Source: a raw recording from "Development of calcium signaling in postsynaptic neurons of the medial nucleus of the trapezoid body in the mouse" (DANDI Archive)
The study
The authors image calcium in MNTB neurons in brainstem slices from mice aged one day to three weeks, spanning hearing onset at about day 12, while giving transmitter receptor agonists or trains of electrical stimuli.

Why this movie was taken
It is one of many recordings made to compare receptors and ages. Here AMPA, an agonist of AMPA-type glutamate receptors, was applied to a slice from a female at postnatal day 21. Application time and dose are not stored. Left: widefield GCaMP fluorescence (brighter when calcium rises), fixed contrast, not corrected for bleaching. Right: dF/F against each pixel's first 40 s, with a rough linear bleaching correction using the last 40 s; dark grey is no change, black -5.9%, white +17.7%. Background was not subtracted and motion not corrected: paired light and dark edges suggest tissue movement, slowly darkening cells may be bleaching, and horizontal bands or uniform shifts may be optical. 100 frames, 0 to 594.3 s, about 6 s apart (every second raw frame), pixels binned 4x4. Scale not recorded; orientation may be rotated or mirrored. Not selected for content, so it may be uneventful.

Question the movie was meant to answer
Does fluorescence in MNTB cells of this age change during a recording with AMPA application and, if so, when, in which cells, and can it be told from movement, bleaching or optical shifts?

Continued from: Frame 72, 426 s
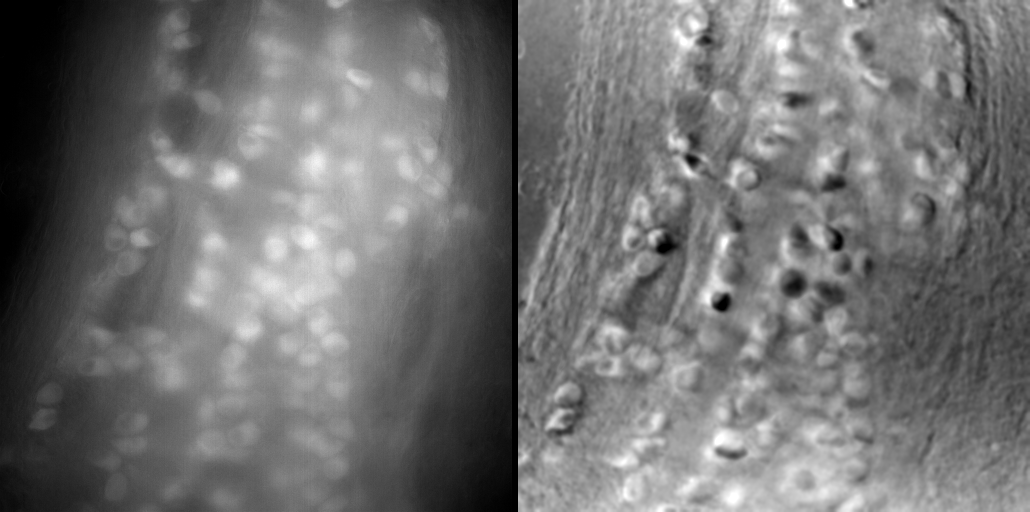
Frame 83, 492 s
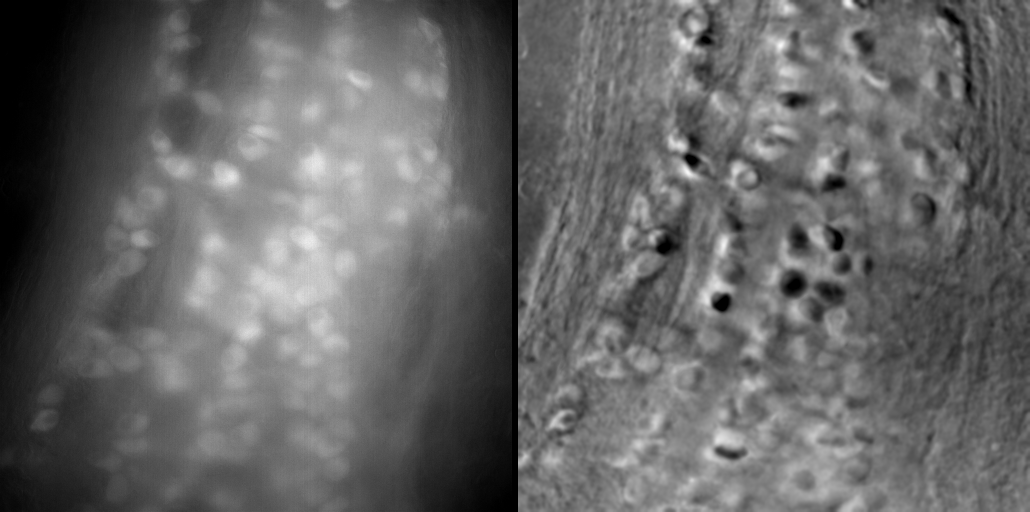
The few MNTB neurons that brightened late now lose their signal, and no others respond. The soma on the fibre-rich flank falls back over about a minute to within about 2% of its level before the rise, and the soma on the opposite margin returns almost fully. A rise of about half a minute and a slower, smooth fall in isolated cells resembles calcium being extruded and taken up by mitochondria as entry stops.

Elsewhere dimming is slower and less specific. Several neurons of the central cluster grow darker and more evenly filled against the neuropil, and other somata near both margins and in the lower nucleus lose paleness. Bleaching more readily explains the central cells, already well below baseline: strongly labelled somata may lose more signal than the rough correction restores. Displacement and focus still contribute, because the slice slid further until about 444 to 462 s and then slipped partly back by 468 s, and the fibre pattern keeps drifting from its original form.

The lift at 456 s and the fall by 480 s include neuropil and fibres, so they are probably optical. No new cell fills from within.

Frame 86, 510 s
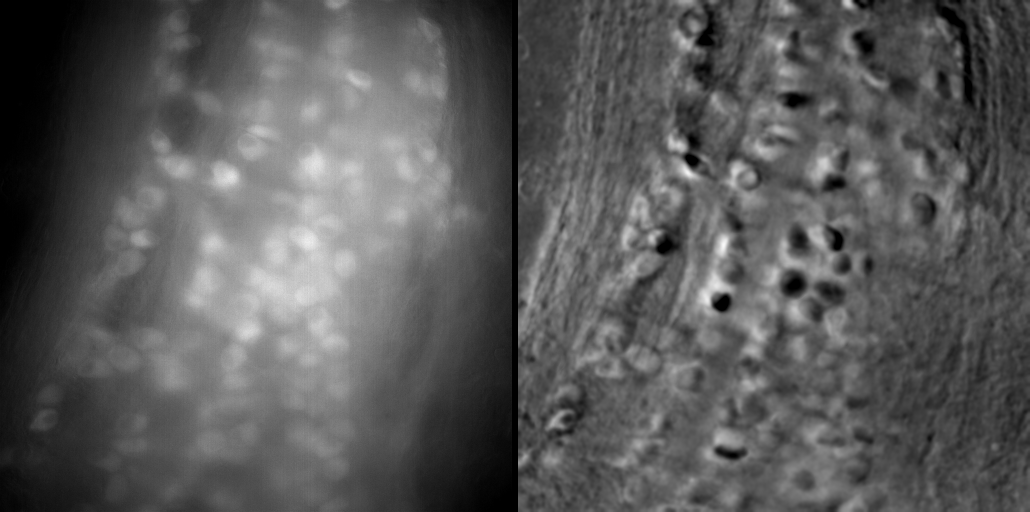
The MNTB neurons neither start a new calcium rise nor visibly recover further over these 18 s. The strong fall in dF/F at 510 s comes within one step, after a slight lift toward both ends of the field at 498 to 504 s. It takes in somata, neuropil, both fibre tracts and nearly cell-free tissue at the upper and lower ends, and nearly spares the middle of the nucleus, so it follows the field rather than the cells and is probably optical; calcium leaving AMPA-stimulated neurons would dim them against their surroundings.

Cell by cell, little has changed. The central neurons stay dark and the late responders near the fibre-rich flank keep their weak pale cytoplasm. The short column and lower somata hold their one-sided rims, so the slice has hardly moved. The slow dimming noted to 492 s does not clearly continue, though 18 s is short for detecting it. These fixed differences now probably reflect displacement, focus and bleaching more than ongoing calcium entry, but a small steady elevation in a few cells cannot be excluded.

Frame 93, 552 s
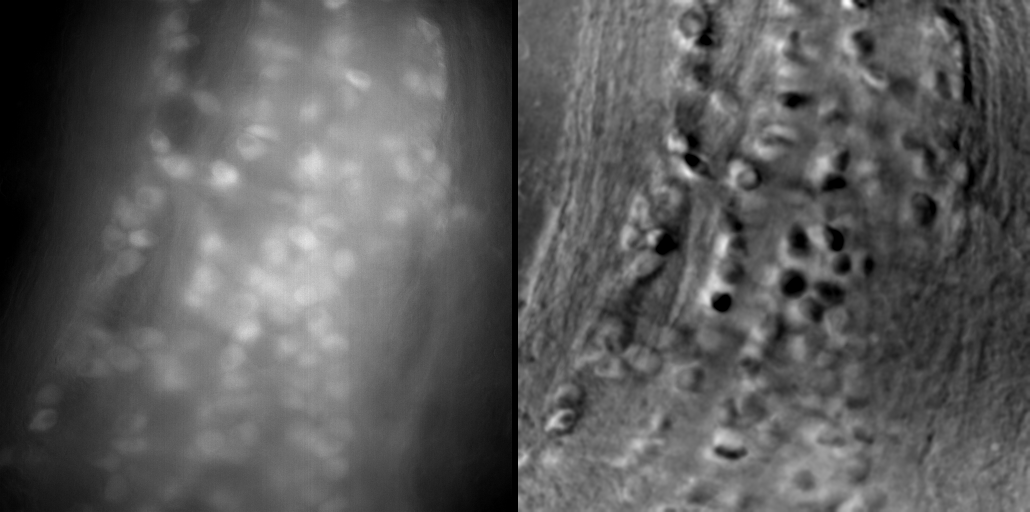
The MNTB neurons show no new calcium response over these 42 s, and any residual AMPA effect is now too small to separate from slow tissue-wide change. The lift at 516 s, strongest toward both ends of the field, comes within one step and includes fibres and neuropil, so it is probably optical. The gradual darkening that follows spreads over the whole field by about 2%, crossing cell borders, unlike calcium being cleared by individual neurons.

The central neurons stay well below the neuropil, with little or only slight further darkening by 552 s, as continued bleaching of strongly labelled cells could produce. Some pale somata in the clustered group on the opposite margin dim a little, but so does the tissue around them, so slow calcium extrusion is possible but unproven. The slice creeps further the same way, so one-sided rims deepen a little on somata and fibres together. Because the bleaching correction is fitted to the final 40 s, an overall drift toward baseline here cannot be read as recovery.

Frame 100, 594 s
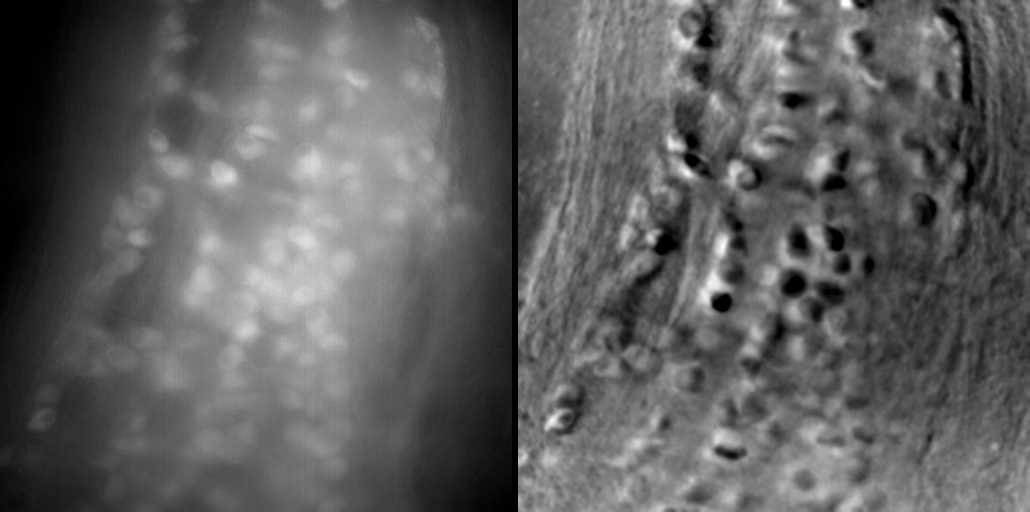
The MNTB neurons end the recording without another recognisable calcium rise, while the tissue slides to its largest sideways offset of the recording, mostly after 576 s. In the clustered group on the margin away from the fibre-rich flank, somata lose a little paleness and the dark edges beside them spread, while the lower short column gains a stronger pale rim without filling from within. Such opposite, edge-bound changes in neighbouring cells fit this drift rather than calcium entry or clearance. The central neurons stay well below the neuropil, as lasting displacement or bleaching of strongly labelled cells would leave them.

Across the movie, calcium is the convincing reading for a small near-synchronous step in scattered somata at 168 s and the patchy rise from 186 s, mostly waning after about 216 s. It is probable for the flank cells that filled between 204 and 246 s and for a few isolated somata that rose after 378 s and faded by 492 s. Gains around 300 s coincided with refocusing. The onset matches that in other AMPA recordings of this study and is absent in a DHPG recording from the same mouse, so AMPA-driven depolarisation is the likely cause of the early response, though without the application time or a vehicle control it remains unproven. No strong synchronous response of the whole nucleus occurred.

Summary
Each MNTB principal neuron is normally driven by one calyx of Held, whose glutamate opens AMPA receptors. Applied AMPA bypasses the calyx and should depolarise the neurons, admitting calcium through voltage-gated channels and perhaps GluA2-poor receptors until desensitisation, buffering and extrusion limit it. Here the neurons first showed no clear response, although from about 30 s the slice shifted, giving somata and fibres alike one-sided relief. At 168 s about 18 scattered somata brightened slightly within one 6 s step. A stronger, patchy rise followed at 186 to 192 s, spread through cells in and below the central cluster, peaked around 204 to 216 s and waned in several from about 222 s. Cells beside the fibre-rich flank filled from about 204 to 246 s; further gains to about 300 s came as the focus changed, and they dimmed from about 324 s. A few isolated somata rose after 378 s, peaked around 414 to 426 s and faded by 492 s. Central neurons ended well below baseline at 594 s, probably through bleaching and displacement. Brief lifts and falls, mostly at both ends of the field, crossed all tissue and were probably optical.

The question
Yes in a subset of cells, with the cause inferred. The step at 168 s and the rise from 186 to about 216 s are very probably calcium: somata in the upper nucleus, short column and central cluster filled from within by up to about 5 to 7% relative to their surroundings, while the relief and fibre sharpness stayed nearly steady. The flank cells' rise to 246 s survives alignment for sideways movement and mostly precedes the main refocusing, so it is probably calcium too; their later gains cannot be separated from focus. A few single-cell rises after 378 s are probably calcium of unknown trigger. The frames at 594 s show mostly displacement, bleaching and one-sided edges. In three other AMPA recordings of this study somata brightened abruptly between about 150 and 174 s, and in a DHPG recording from the same mouse none did despite similar drift, which supports AMPA as the trigger. Without the application time or a vehicle control this is not proof, and silent cells may simply be out of focus or injured.

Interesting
1. Brightly, evenly filled central somata fell furthest below baseline, whereas many cells that paled around 300 s had dark centres. Elsewhere, nuclear accumulation of GCaMP is harmful to neurons [PMC5904127], so these groups may differ in health or resting calcium. Low confidence, since bright cells also bleach more, and the large central neuron did respond. Test with confocal stacks, a calcium-independent red marker and a viability dye.

2. The first step was near-synchronous but small, and the larger rises were then staggered over tens of seconds, with a few cells more than three minutes later. A rising drug concentration, differences in AMPA receptors, potassium channels or buffering, and for the latest cells spontaneous activity or failing calcium control, could explain this. Moderate confidence for the early cells, low for the latest. Test with local AMPA puffs, a co-applied dye to track arrival, and patch recordings.

3. The slice deformed, and somata beside the fibre-rich flank that were indistinct at 0 s were clear by 300 s. Agonist-evoked swelling is possible, but movement began long before the calcium rise and the DHPG recording from the same mouse drifted at least as far without a response, so perfusion or slice relaxation is likelier. Moderate confidence. Test with vehicle and AMPA-antagonist controls while tracking depth.

